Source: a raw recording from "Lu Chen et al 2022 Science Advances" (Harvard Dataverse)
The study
Six awake head-fixed mice were imaged with a miniscope and a behaviour camera during air, heat or von Frey filament stimuli to the face, with full whiskers or none. Code deposited with the data scores stimuli, whisking and wiping.

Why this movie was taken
It is one of 36 miniscope sessions, here mouse c2h2 (C57, on a wheel), whiskers intact, given innocuous hand-delivered air puffs (up to 1 s) to the whisker pad every 20-30 s. One-photon imaging of synapsin-GCaMP6f (calcium sensor) in layer 2/3 of barrel cortex, around the C2 barrel. Large left panel: local dF/F, smoothed, broad background changes subtracted; brighter = more calcium; black = each pixel's 30th percentile, white = +7.8%. Vessel outlines there can come from motion or blood volume. Top right: raw fluorescence, same field at half size. Bottom right: camera view of the mouse. 160 frames, 0.2 s each (mean of 4 at 20 Hz), covering 117.0-149.0 s of an 11-min recording; an arbitrary excerpt that may be uneventful. Brain panels are rigidly motion-corrected. Puff times were not deposited; the tool or a fingertip may enter the camera view. Whisk cycles are not resolved, camera sync is approximate, and pixel size is unknown.

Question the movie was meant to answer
Does calcium activity in barrel cortex change over the session, where in the field, and does any change accompany visible stimuli or movements of the mouse?

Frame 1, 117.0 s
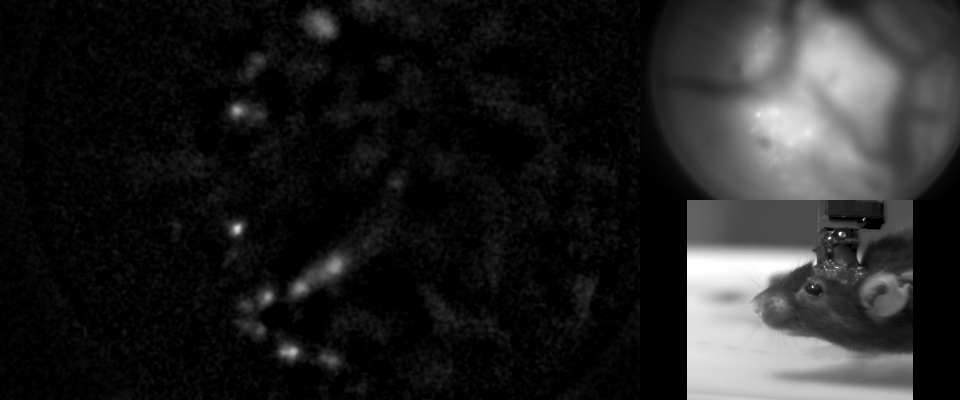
Layer 2/3 neurons of the barrel cortex turn whisker contact into sparse spiking. Deflecting a whisker excites trigeminal afferents, and the signal passes through the brainstem and thalamus to layer 4, then up to these cells, which also receive motor and arousal-related input. Each spike lets calcium in through voltage-gated channels. GCaMP6f, expressed in neurons from the synapsin promoter, binds it and brightens, then dims over several hundred milliseconds as calcium is cleared, so the signal is a slow, indirect record of firing. The experiment asks whether innocuous air puffs to the whisker pad recruit these neurons, and which ones, in an awake mouse that can also whisk and move.

At this moment activity is sparse. A few compact, probably somatic spots stand above their own baselines, several within the cluster of bright cells in the raw view, while most of the field stays near baseline. The elongated streak holds brighter, cell-like spots, but its diffuse part could be neuropil, out-of-focus processes or a vessel-edge effect. The mouse has its eye open and no puff tool or fingertip is visible near its face, so these cells are probably firing spontaneously or still clearing calcium from earlier activity; one frame cannot separate the two.

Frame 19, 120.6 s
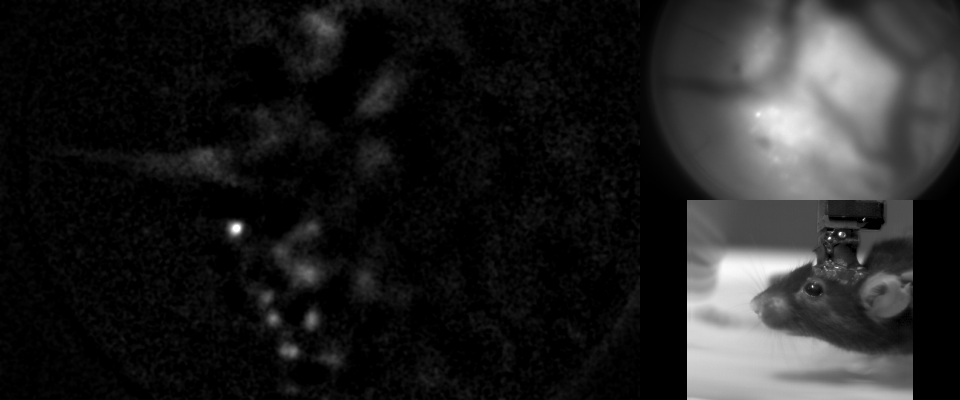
The active ensemble in barrel cortex changes membership while the mouse runs on the wheel, with no field-wide rise. A dark mark on the wheel swings past the snout at about 117.4 s and again at 120.4 s, so the wheel is turning. In other work, running with its accompanying whisking raises activity in most layer 2/3 barrel-cortex neurons even without touch (PMC6565743). Much of this firing is therefore probably run-related, though none is shown to be.

One neuron dims to a low at 117.8 s, climbs back to a peak near 118.6 s, fades gradually until 119.8 s and rises again by 120.4 s. That pattern suggests two bouts of spiking, the first outlasting a single GCaMP6f transient. Cells in the upper group fade, as does the oblique streak, while others in the lower cluster rise at different times, two only from about 120.2 s. Such staggered turnover fits sparse layer 2/3 firing better than one shared sensory volley. The tapered band follows a vessel in the raw view and probably reflects blood volume or residual motion.

A blurred hand appears ahead of the snout at 120.6 s, without visible contact. The ensemble was already changing, so this is not yet evidence of a puff response.

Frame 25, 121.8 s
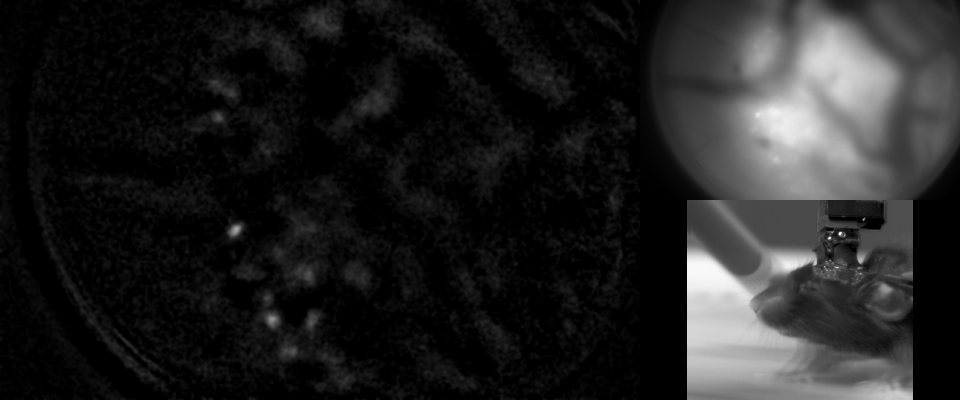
The mouse now shows a strong facial reaction, probably to an air puff, while compact activity in barrel cortex falls overall. A tube is ahead of the face by 120.8 s and stays close. The eye loses contrast at 121.4 s and is closed or hidden by 121.6 s, as the ear folds and the facial fur ruffles, with a pale patch near the whisker pad. Airflow could part the fur and bend the ear, while trigeminal input would drive a protective blink through the brainstem, without needing cortex.

In barrel cortex, one previously quiet upper neuron rises faintly at 121.2 s, is clear at 121.4 s and is already fading by 121.8 s, when a second upper source appears. A lower-cluster cell also climbs between 121.2 and 121.6 s. The two earliest begin before the full facial reaction, so whisker contact, whisking or chance remain possible, especially with approximate synchrony. The formerly brightest neuron dims, and the summed compact signal drops to less than half its earlier level by 121.8 s. Inhibition recruited by the stimulus could contribute, but the vessel band also fades and vessel and rim outlines spread, so brain movement may exaggerate the drop.

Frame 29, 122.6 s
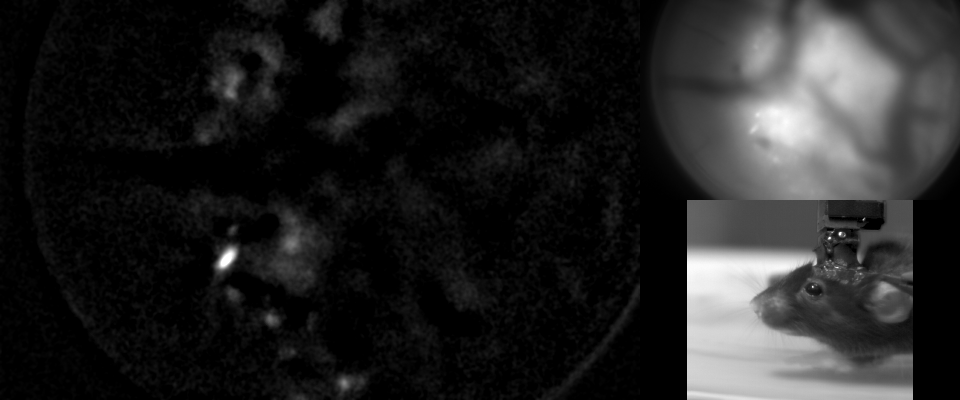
Puff-related input is probably ending as the mouse recovers, yet the active ensemble in barrel cortex grows again instead of simply decaying. The eye starts to reopen at 122.0 s with the tube still at the snout and is wide open by 122.2 s as the tube withdraws, so the lid reflex relaxes quickly once the airflow presumably stops.

The neuron brightest at 121.8 s keeps dimming, as expected when firing falls and calcium is cleared. An elongated source beside it appears faintly at 122.2 s and climbs to the strongest signal by 122.6 s, when it also stands out in the raw view. A continuing rise after the tube leaves implies further spiking, rather than a single volley during the puff. In the upper group, the source that appeared at 121.8 s grows into a small patch of cells by 122.6 s, and a spot beside the horizontal vessel emerges at 122.4 s. Their onset just after the facial reaction makes them plausible puff-recruited neurons, though whisking, running, arousal or an offset response are alternatives.

A cell at the lower edge and a diffuse patch, perhaps neuropil, also brighten, while parts of the lower cluster fade. The horizontal vessel darkens between brighter flanks, which could reflect blood volume or a focus change, while the rim outlines on one side subside by 122.4 s.

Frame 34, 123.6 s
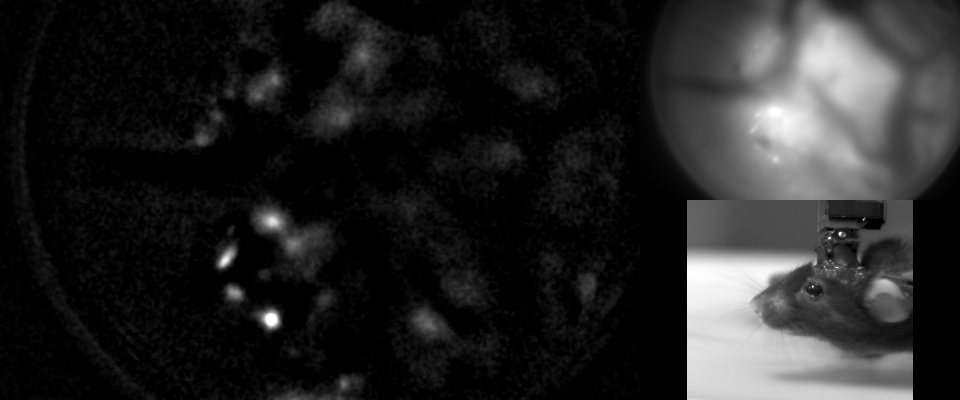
Recruitment in barrel cortex broadens after the tube has gone, to its widest extent so far, with different neurons peaking in turn. The area lit above about +1.2% roughly doubles its pre-puff value by 123.6 s. The elongated source stays bright until about 123.0 s, then dims gradually, consistent with reduced firing and calcium clearance over several hundred milliseconds. Meanwhile a neuron in the lower cluster climbs from 122.8 s to become the brightest by 123.4 s, another emerges around 123.2 s from a previously dark spot beside the diffuse patch, and a third follows by 123.6 s. These rise too late and too gradually to be a single volley from the puff itself; continued spiking is more likely.

Weaker, broader patches also strengthen across the vessel-divided field from about 123.0 s. They could be neuropil or deeper, out-of-focus neurons. The horizontal vessel is darkest against the tissue near 123.0 s, however, so blood volume, slight brain motion or a focus change may contribute.

The mouse keeps its eye open, its whiskers remain fanned, and its ear has turned by 123.6 s. A delayed puff response, ongoing whisking, running or post-puff arousal could all drive this later activity; with one event, spontaneous turnover cannot be excluded.

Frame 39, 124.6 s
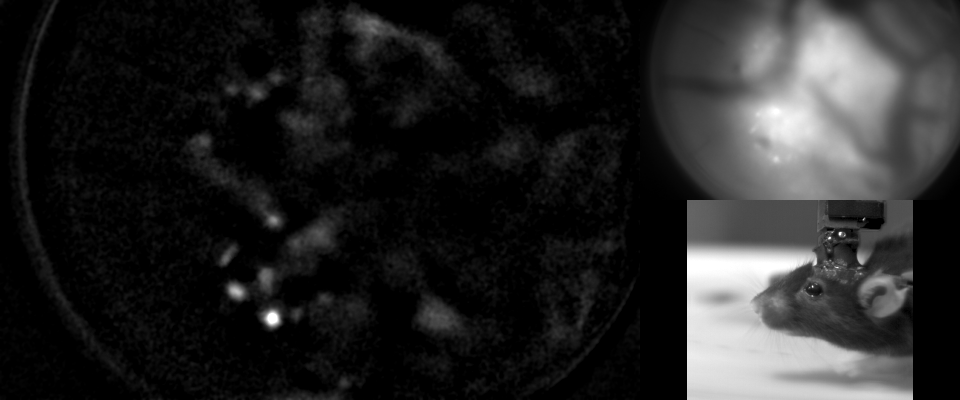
The later ensemble in barrel cortex narrows to a few persistent neurons as the broad post-puff activity subsides. The lower-cluster neuron that had become brightest stays near the top of the scale throughout, longer than one GCaMP6f transient would last, so it probably keeps firing. Its neighbour peaks at about 124.0 s and then fades, and the neuron beside the horizontal vessel peaks near 123.8 s and falls to half by 124.6 s. The elongated source keeps fading and the uppermost cell of the cluster dims, as expected when spiking slows and calcium is cleared. Several upper cells and diffuse patches also weaken.

The mouse keeps running: patterned parts of the wheel pass from 123.8 s, a paw shows beneath the head by 124.2 s, and the ear rotates while the eye stays open. Locomotion and arousal could sustain some cells, but others decline during the same movement, so there is no uniform gain increase.

At 124.4 s the oblique streak returns abruptly with the rim and a vessel-like band. This shared timing favours brain motion or focus change for its diffuse part over neuropil firing, and makes the small spot emerging within the lower cluster uncertain.

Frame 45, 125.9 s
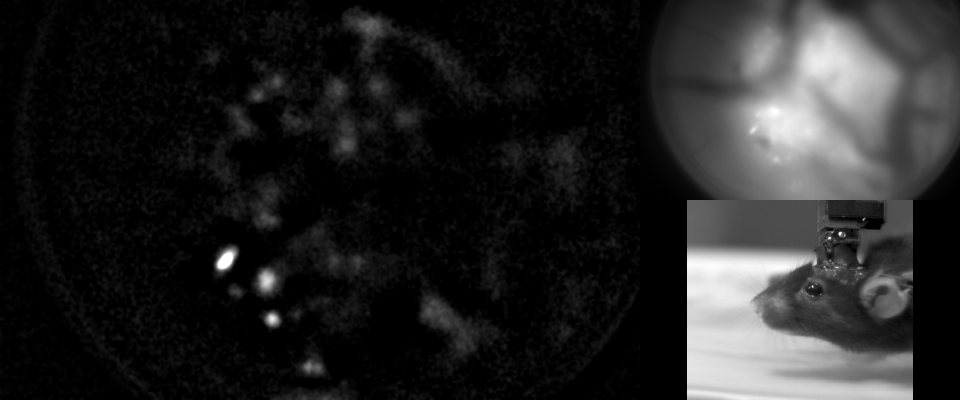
Activity in barrel cortex shifts again within the lower cluster, with no shared rise. Signal at the elongated source that had faded after the puff rekindles from about 125.1 s, nears saturation by 125.5 s and stays bright, also standing out in the raw view. Its centre sits slightly lower and its outline is rounder at first than after the puff, so a second, overlapping neuron probably contributes, with new spiking in one or both. The small spot that emerged within the lower cluster also grows as the rim outline subsides and peaks near 125.3–125.5 s, which favours a real neuron. The formerly brightest cell dims gradually and its neighbour fades to a faint spot, as expected when firing falls and calcium is cleared. A weak source appears near the lower edge at 125.5 s.

The mouse keeps running, and the dark mark on the wheel swings past its snout between 124.6 and 125.5 s. The eye stays open, the fur is unruffled and no tube is near, so no puff reaction is evident; running, whisking or spontaneous firing are the candidates.

The oblique streak outlasts the rim and fades gradually, so neuropil or out-of-focus activity may contribute as well as motion.

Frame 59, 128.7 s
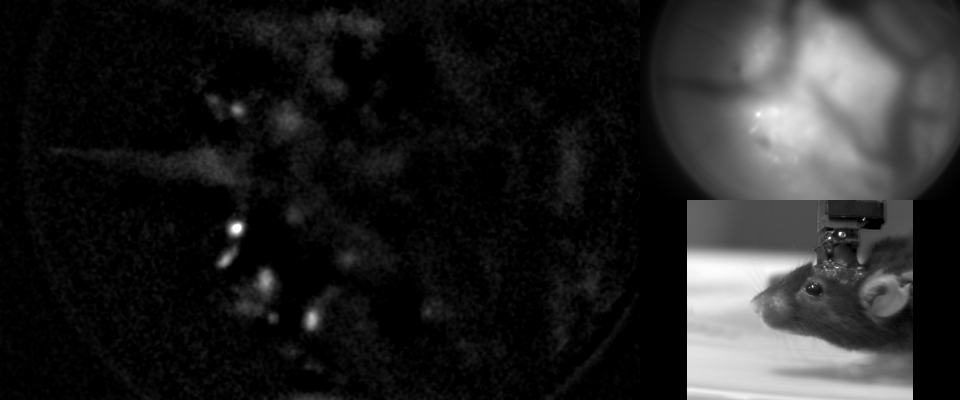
The mouse blinks briefly without a tool in view, and the active ensemble in barrel cortex turns over in the following seconds. The eye narrows at 126.7 s, is nearly shut at 126.9 s and is open again by 127.1 s, with no ruffled fur or folded ear. A spontaneous blink, or one triggered during running, is therefore likelier than a puff. The dark wheel mark passes ahead of the snout only afterwards, between 127.3 and 127.9 s.

A cell at the lower edge of the cluster emerges faintly at 126.7–126.9 s and strengthens by 127.7 s. A spot beside the horizontal vessel brightens to about 127.1 s and then fades. A round neuron beside the elongated source is clear only by 127.7 s and then becomes the brightest; it occupies the same place as the neuron that led before the first puff, so it is probably firing again. Its rise is too late to be tied to the blink. The elongated source dims gradually, consistent with reduced spiking and calcium clearance. The vessel band appears near the blink but returns at 128.7 s with the eye open, so brain motion or blood volume fits better than firing.

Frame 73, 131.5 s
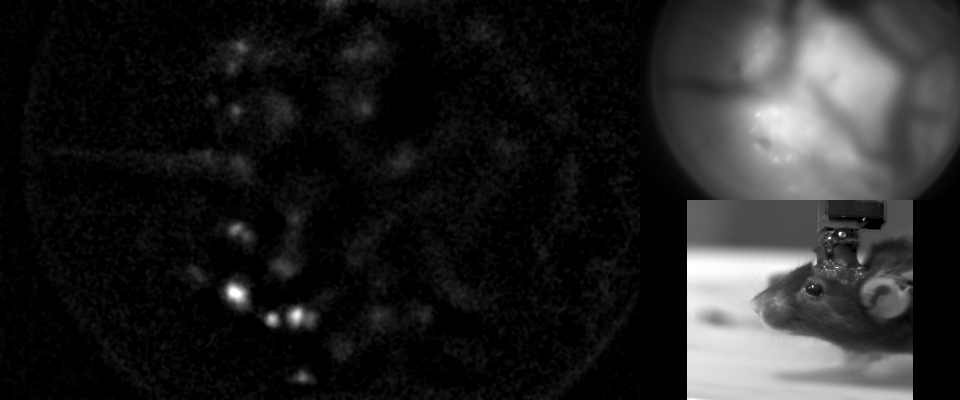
The active ensemble in barrel cortex passes through another staggered handover while the mouse keeps running. The round neuron dims gradually from about 129.7 s, as slowing spiking and calcium clearance would produce, and the elongated source nearly disappears by 131.1 s. A small cell in the lower cluster, probably the one that led at 123.6 s, climbs from 129.7 s and is brightest at 130.1–130.9 s. As it declines, a larger neighbour rises from about 130.7 s, as a dimmer cell overlapping it fades, and leads at 131.5 s. Another cell strengthens beside the fading lower-edge one, so adjacent neurons take separate turns, arguing against movement of one source.

Patterned parts of the wheel pass beneath the head at 129.5–130.3 s, when the rim outline also shifts. Running or arousal could contribute, but opposite changes among neighbours argue against shared gain or motion alone.

The dark wheel mark swings past the snout between 130.5 and 131.7 s. The eye stays open, the fur is unruffled and no tube is present, so this handover occurs without a puff.

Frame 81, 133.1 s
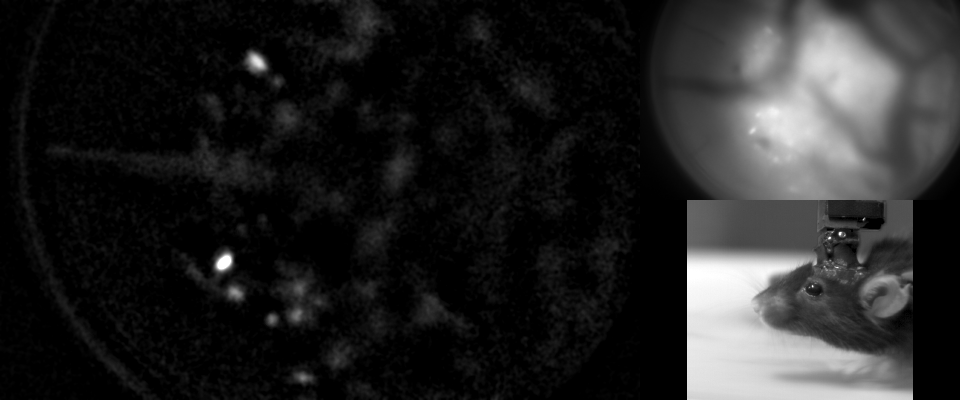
Two layer 2/3 neurons take over in sequence as the previous leader falls silent. That leader dims steadily from 131.7 s, as expected when spiking slows and calcium is cleared. A compact neuron in the upper group rises from 131.7 s, is bright by 132.1 s and strengthens to 132.5 s, which suggests repeated spiking. Another is only faint at 132.5 s but near the top of the scale by 132.9 s and also stands out in the raw view, so it probably fires a burst. It overlaps the elongated source but is rounder and centred slightly lower, so it is probably the separate neuron suspected at 125.5 s.

The mouse keeps running with its eye open and fur unruffled, and only the wheel mark passes the snout, at 131.5–131.7 s. With no tube present, running, whisking or spontaneous firing are likelier drivers of both rises than an applied stimulus.

The oblique streak fades at 131.7 s and returns at 132.1 s as the rim outline switches sides, again favouring brain motion for its diffuse part. The two compact rises outlast that shift while their neighbours keep their places, so motion explains them poorly.

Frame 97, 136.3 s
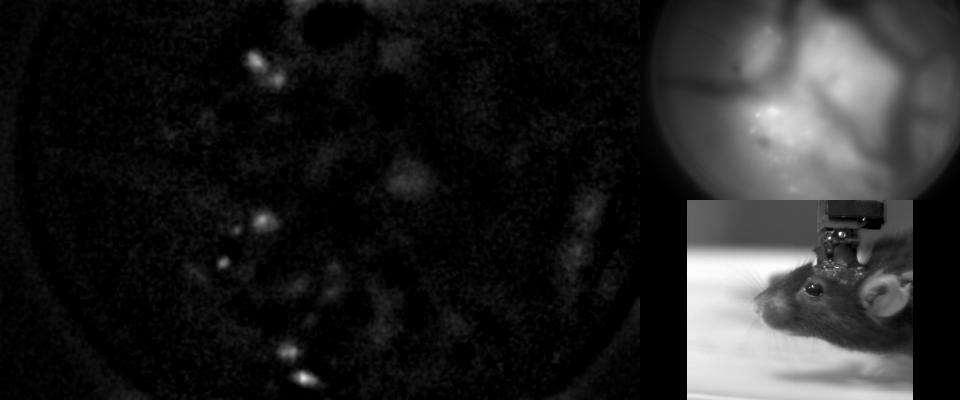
The active ensemble in barrel cortex shifts toward the lower edge of the cluster, and overall activity then quiets. The lower-edge neuron, moderate at 133.1 s, is bright by 133.7 s and still prominent at 136.3 s, so it probably keeps firing. The burst cell beside the former leader dims steadily from about 133.3 s, and the upper neuron follows from 134.3 s more slowly, as expected when spiking wanes and calcium is cleared. A neuron beside the horizontal vessel flares briefly, peaking at 134.1 s. Two more cells rise from about 134.5 s, one next to the lower-edge neuron and one above the burst cell, and both peak near 135.7–135.9 s; a neighbour of the upper neuron emerges by 136.3 s.

The mouse keeps running, and the wheel mark passes its snout at 134.1–134.5 s with the eye open, the fur unruffled and no tube present. The later pair therefore rises without an applied stimulus, so running, whisking or spontaneous firing are the candidates.

Diffuse patches and the vessel band weaken as the rim outline switches sides and a dark patch opens beside a vessel, so motion, focus or blood volume may contribute as well as quieter neuropil.

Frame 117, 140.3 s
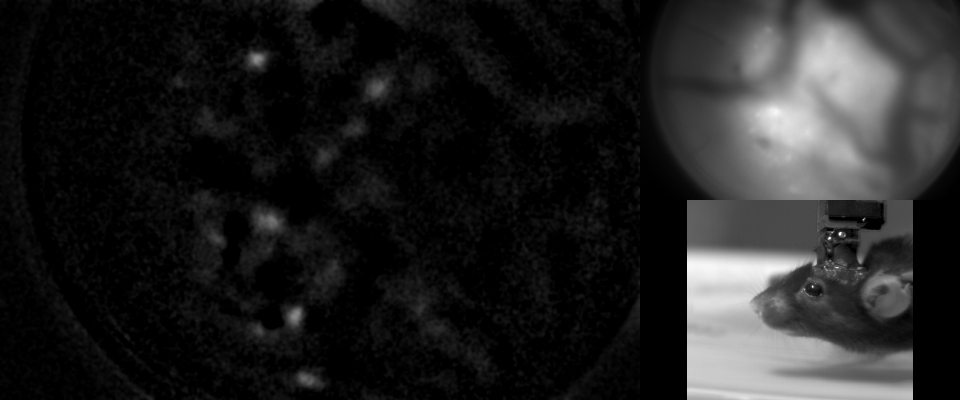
Activity in barrel cortex stays low, and the few active cells change places without a shared rise. A lower-cluster neuron, faint at 136.9 s, is bright by 137.5 s and then fades, while the lower-edge neuron strengthens around 137.7 s and dims gradually. The small cell above it weakens steadily and is nearly gone by about 140 s. The upper neuron eases until about 137.1 s and rebrightens at 138.3 s as its neighbour disappears, so the pair is not co-active. A broader source deeper in the field, well away from that pair, emerges from about 137.7 s and holds from 138.7 s, with weaker spots below it by 140.3 s, when another lower-cluster cell also strengthens. These slow, staggered changes suggest repeated spiking.

Dark patches open within the cluster from 138.9 s, and vessel outlines strengthen by 140.3 s. Quieter neurons or neuropil could contribute, but so could motion or focus change.

The mouse keeps running with its eye open; the same dark wheel mark passes the snout at 136.5–137.1 s and 138.9–139.7 s, one turn about every 2.4 s. Running is thus as brisk as before while cortical activity is low, so locomotion alone does not set the level.

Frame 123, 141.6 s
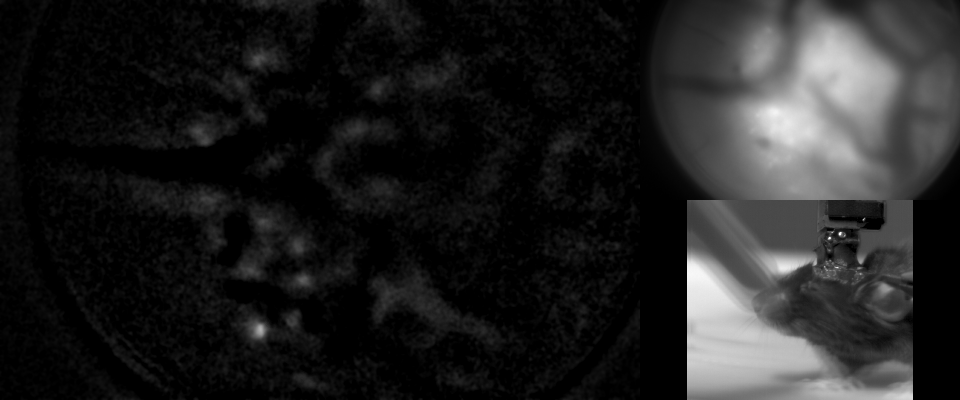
The mouse probably receives another puff, and compact activity in barrel cortex is near its lowest level as the face reacts. A tube enters from above at 140.7 s. The eye loses contrast at 141.2 s and is closed or hidden by 141.4 s as the fur ruffles and the ear folds, about 20 s after the first reaction, matching the puff schedule. Airflow and a brainstem blink reflex could both contribute.

One lower-cluster neuron climbs from 140.7 s and leads by 141.2 s. A spot beside the horizontal vessel appears at 140.9 s, peaks at 141.2 s and fades. Both start before the clear facial reaction, so they are not demonstrably puff-evoked. Another lower-cluster cell strengthens from 141.2 s, making it a better candidate, while the lower-edge neuron and upper cells dim. The first puff likewise coincided with a low in compact signal, but activity here was already weak, so suppression by the stimulus is unproven.

The horizontal vessel stands out darker as its flanks brighten and outlines spread. This builds on a slow darkening that began before the puff, so it is not purely a puff response; brain motion, focus or blood volume could contribute.

The mouse keeps moving, with the wheel mark crossing at 141.4 s.

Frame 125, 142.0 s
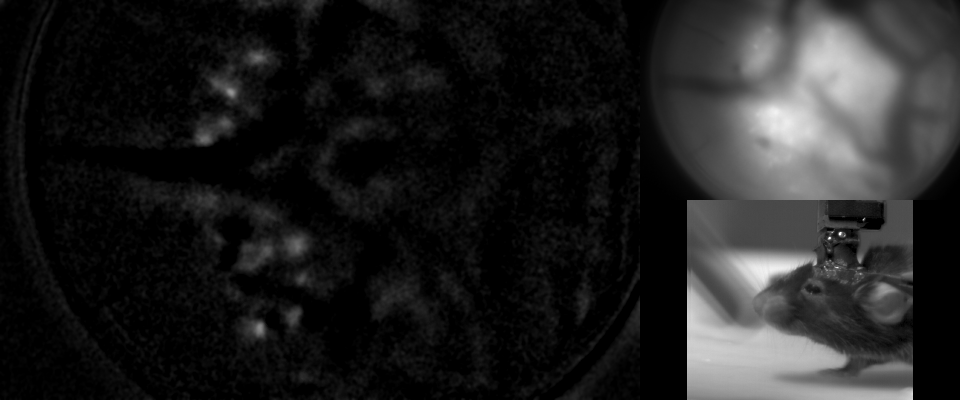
The mouse begins to recover from the probable puff while a small group of neurons in the upper part of the active field joins in. The eyelid opens to a slit at 141.8 s and wider, but not fully, by 142.0 s, and the facial fur settles. The tube is still moving just ahead of the snout, so the airflow has probably stopped or missed the face and the blink reflex is relaxing.

In barrel cortex, one upper neuron emerges at 141.8 s and strengthens by 142.0 s, when a neighbour beside the horizontal vessel also brightens. An upper source at almost the same place appeared 0.2 s after the eye closed at the first puff, and this rise comes about 0.4 s after, within the uncertainty of synchrony. That repetition strengthens the case for puff-recruited cells, but tube contact or renewed whisking with the fanned whiskers could recruit them too. In the lower cluster, the brightest neuron dims while two others strengthen, so there is no shared volley.

The rim outline switches sides at 142.0 s and the diffuse streak weakens, suggesting brain motion. The first upper rise precedes that shift, so motion alone explains it poorly.

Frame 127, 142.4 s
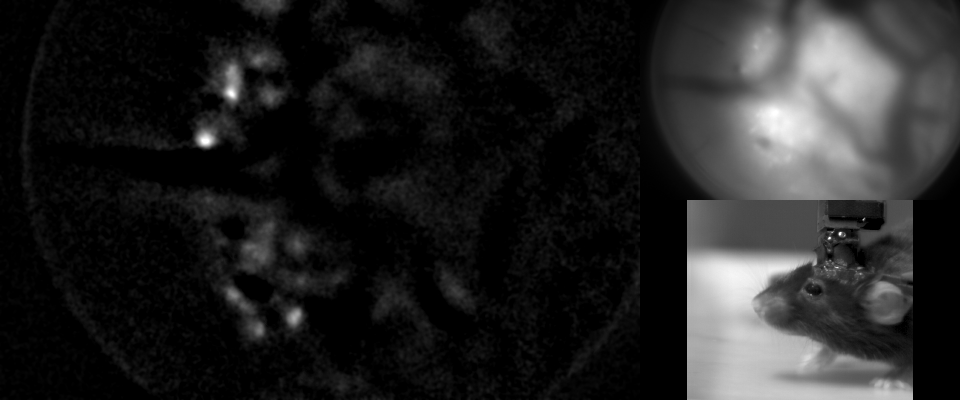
Barrel cortex neurons keep recruiting after the probable puff, most strongly in the upper group. The neuron beside the horizontal vessel climbs steadily to the brightest signal by 142.4 s, the first upper neuron strengthens and lengthens as an adjoining cell joins, and a weaker neighbour emerges. A rise continuing after the tube withdraws at 142.2 s suggests further spiking. The lit pattern resembles the one that followed the first puff: in the upper group it matches 122.0–123.0 s better than any other time since the excerpt began (correlation up to 0.74), although the cells are brighter now. A reproducible puff-related response there is therefore plausible. In the lower cluster the ensemble differs: one previously bright neuron dims while lower-edge cells strengthen.

The eye narrows again at 142.2 s and is wide open only by 142.4 s, perhaps a second partial blink. Forepaws change position by 142.4 s and the mouse keeps moving, making running, whisking or arousal alternatives to a delayed sensory response. Diffuse patches also broaden and the horizontal vessel is again dark between bright flanks. Neuropil could contribute, but so could blood volume, brain settling or focus change.

